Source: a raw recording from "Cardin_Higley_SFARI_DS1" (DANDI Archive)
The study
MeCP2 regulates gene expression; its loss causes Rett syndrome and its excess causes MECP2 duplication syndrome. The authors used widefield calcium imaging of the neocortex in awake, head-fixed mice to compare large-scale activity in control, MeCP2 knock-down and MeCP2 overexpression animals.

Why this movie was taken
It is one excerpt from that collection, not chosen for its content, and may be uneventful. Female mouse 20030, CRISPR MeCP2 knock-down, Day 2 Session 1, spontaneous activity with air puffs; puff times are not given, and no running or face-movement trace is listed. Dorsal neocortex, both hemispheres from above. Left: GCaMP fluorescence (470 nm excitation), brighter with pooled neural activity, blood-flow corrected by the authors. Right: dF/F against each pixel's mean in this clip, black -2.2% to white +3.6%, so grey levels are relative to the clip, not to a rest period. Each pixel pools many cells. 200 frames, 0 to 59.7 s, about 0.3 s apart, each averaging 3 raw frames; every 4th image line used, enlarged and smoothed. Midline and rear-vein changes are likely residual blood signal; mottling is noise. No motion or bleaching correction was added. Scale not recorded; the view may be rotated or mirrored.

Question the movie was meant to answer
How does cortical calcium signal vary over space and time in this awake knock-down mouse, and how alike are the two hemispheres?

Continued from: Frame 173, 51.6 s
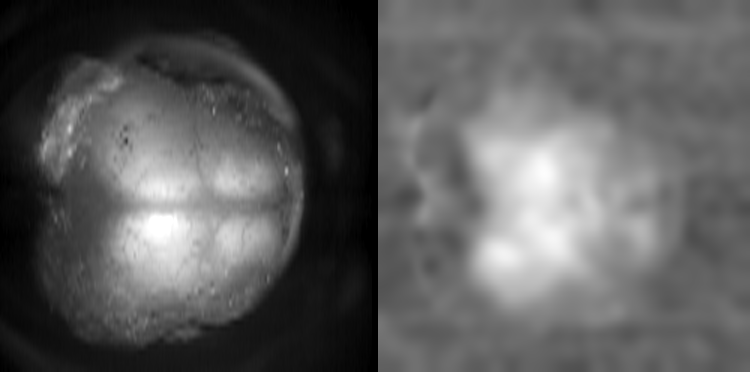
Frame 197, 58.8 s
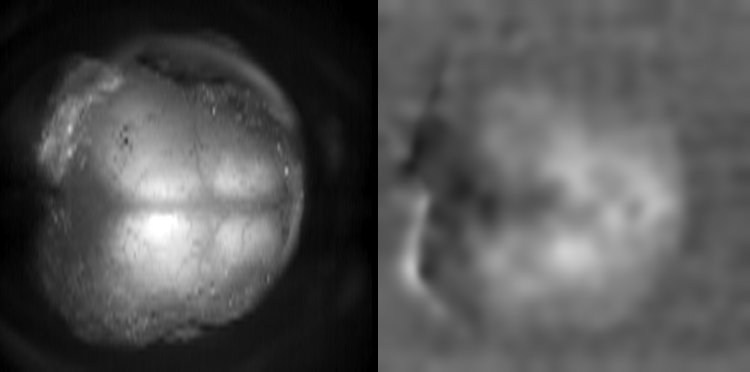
The cortex stays in a sustained high-activity state, and the balance of activity moves from the large fields toward the smaller pair. By 52.8 s the midline core of the large fields has fallen to about its clip average, leaving mirrored lateral patches, but it refills by 53.4 s. By 54.0 s a strong surge fills both hemispheres, peaking laterally in the one that had only a medial peak at 51.6 s. Activity is moderate and bilateral at 55.2 and 56.4 s, then gathers around the border between the pairs by 57.6 s. Now the core is low again, near or just below average, while the border region and smaller pair stay active.

Continued arousal-related drive probably keeps the network excitable, while adaptation limits the large fields and the smaller pair keeps its own input. No general trough interrupts this state: pooled over the visible cortex, activity stays well above the clip average throughout. The returning midline low may be residual blood signal, as may small dark spots within the smaller fields. Strong edge shifts recur, for example at 54.0, 56.7, 57.6 and 58.8 s; they fit continued movement and make the adjoining margin's low uncertain.

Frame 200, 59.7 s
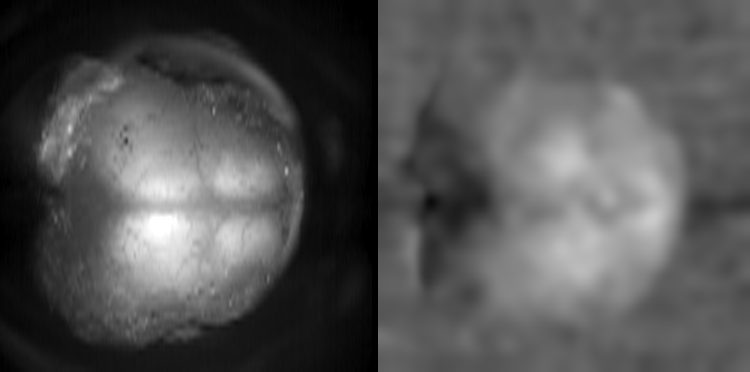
The cortex ends the clip in a sustained high-activity state, still weighted toward the smaller pair although the large fields strengthen. Mirrored patches stand on either side of the midline near the border between the pairs by 59.1 s. Activity then spreads through both hemispheres by 59.4 s, largely refilling the midline core, and is still broad at 59.7 s, strongest in those patches and toward the far end of the smaller pair, probably the front of the brain.

Shared arousal-related or thalamic drive, with recurrent and callosal excitation, probably re-engages the large fields as adaptation wears off, yet they remain about 1% above their mean against about 1.5% in the smaller pair. The low deepening at the large fields' far end lies in dim tissue beside an edge whose shifts reverse between 59.1 and 59.4 s, so movement or blood signal may explain it better than silenced neurons.

Across the clip, the hemispheres mostly rise and fall together but differ in peak position, strength and sometimes lead. Without a control or puff times, neither knock-down nor stimulus effects can be judged.

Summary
Neocortical areas exchange excitation within and between hemispheres, while thalamic and neuromodulatory inputs set their shared excitability; GCaMP reports the resulting calcium, pooled over many cells. Averaged over the visible cortex, activity stayed below its clip average until about 26 s, with dips (0.3, 4.2, 10.5 s) and brief rebounds, held most steadily low from 15.0 to 22.5 s. The large fields of both hemispheres then climbed from 25.8 s to a strong burst at 27.6 s, and activity spread toward the smaller, probably frontal, pair. Repeated surges followed, with peaks near 34.2, 44.1 and 54.0 s, separated by shared troughs (37.5, 42.6 and 48.0 s). A medial focus between flanking lows remained at 36.6 s; a sudden bilateral ignition at 51.6 s began a final active state that lasted to the end, weighted toward the smaller pair (59.7 s). Shared, probably arousal-related drive and recurrent excitation could build surges, while inhibition, adaptation and calcium clearance end them. Tissue-edge shifts suggest movement accompanied several surges, and they were mostly quiet in the troughs.

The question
The movie answers this partly. Calcium signal varies over fractions of a second to several seconds, from focal patches to nearly the whole visible cortex, and the large and smaller fields can diverge (25.5 s). The hemispheres are much alike: matching large fields correlate at about 0.97 to 0.99 over the clip and about 0.96 after slow changes are removed, with no lag resolved at 0.3 s. Shared drive, callosal coupling and any common residual blood signal would all raise this. They are less alike in detail: peaks differ at 27.6 and 51.6 s, and one side leads at 42.9 s before its partner overtakes it by 44.1 s. A single control mouse clip shows similarly high left-right correlation (about 0.99), so such matching is not by itself a knock-down feature. Residual blood signal, missing puff and movement times, and no matched control group prevent conclusions about stimuli or knock-down. Brain displacement is too small to explain the cortical changes.

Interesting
First, the cortex shifts from low before 26 s to surge-rich activity afterwards, while edge shifts roughly double, which could mark a transition to movement and arousal. In another session of this mouse, cortical signal and the same kind of edge shift both followed face movement (correlations about 0.9 and 0.8), so I favour this reading, although the order of cause is unknown. In other mice, acetylcholine and noradrenaline axons in cortex are active with such movement (PMC10238096). Pupil, face and running recordings aligned with puff times would test it.

Second, the smaller pair has partly independent dynamics, mainly in the low state: its correlation with the large fields is about 0.5 before 26 s and about 0.9 afterwards. It recovers earlier at 49.2 s and stays active as the large core dips at 58.8 s. Strong shared drive may override separate inputs when the network is active, though the larger swings then also raise the correlation. I am moderately sure the difference is neural. Registration to an atlas and sensory mapping could test it.

Third, surges end differently: medial cortex hollows first at 28.5 s but fades last at 34.5 and 44.7 s. Inhibition may be recruited differently each time. My confidence is low because blood signal affects the midline, above all at its probable rear end. Interneuron imaging and a calcium-independent fluorescence control could separate these explanations.

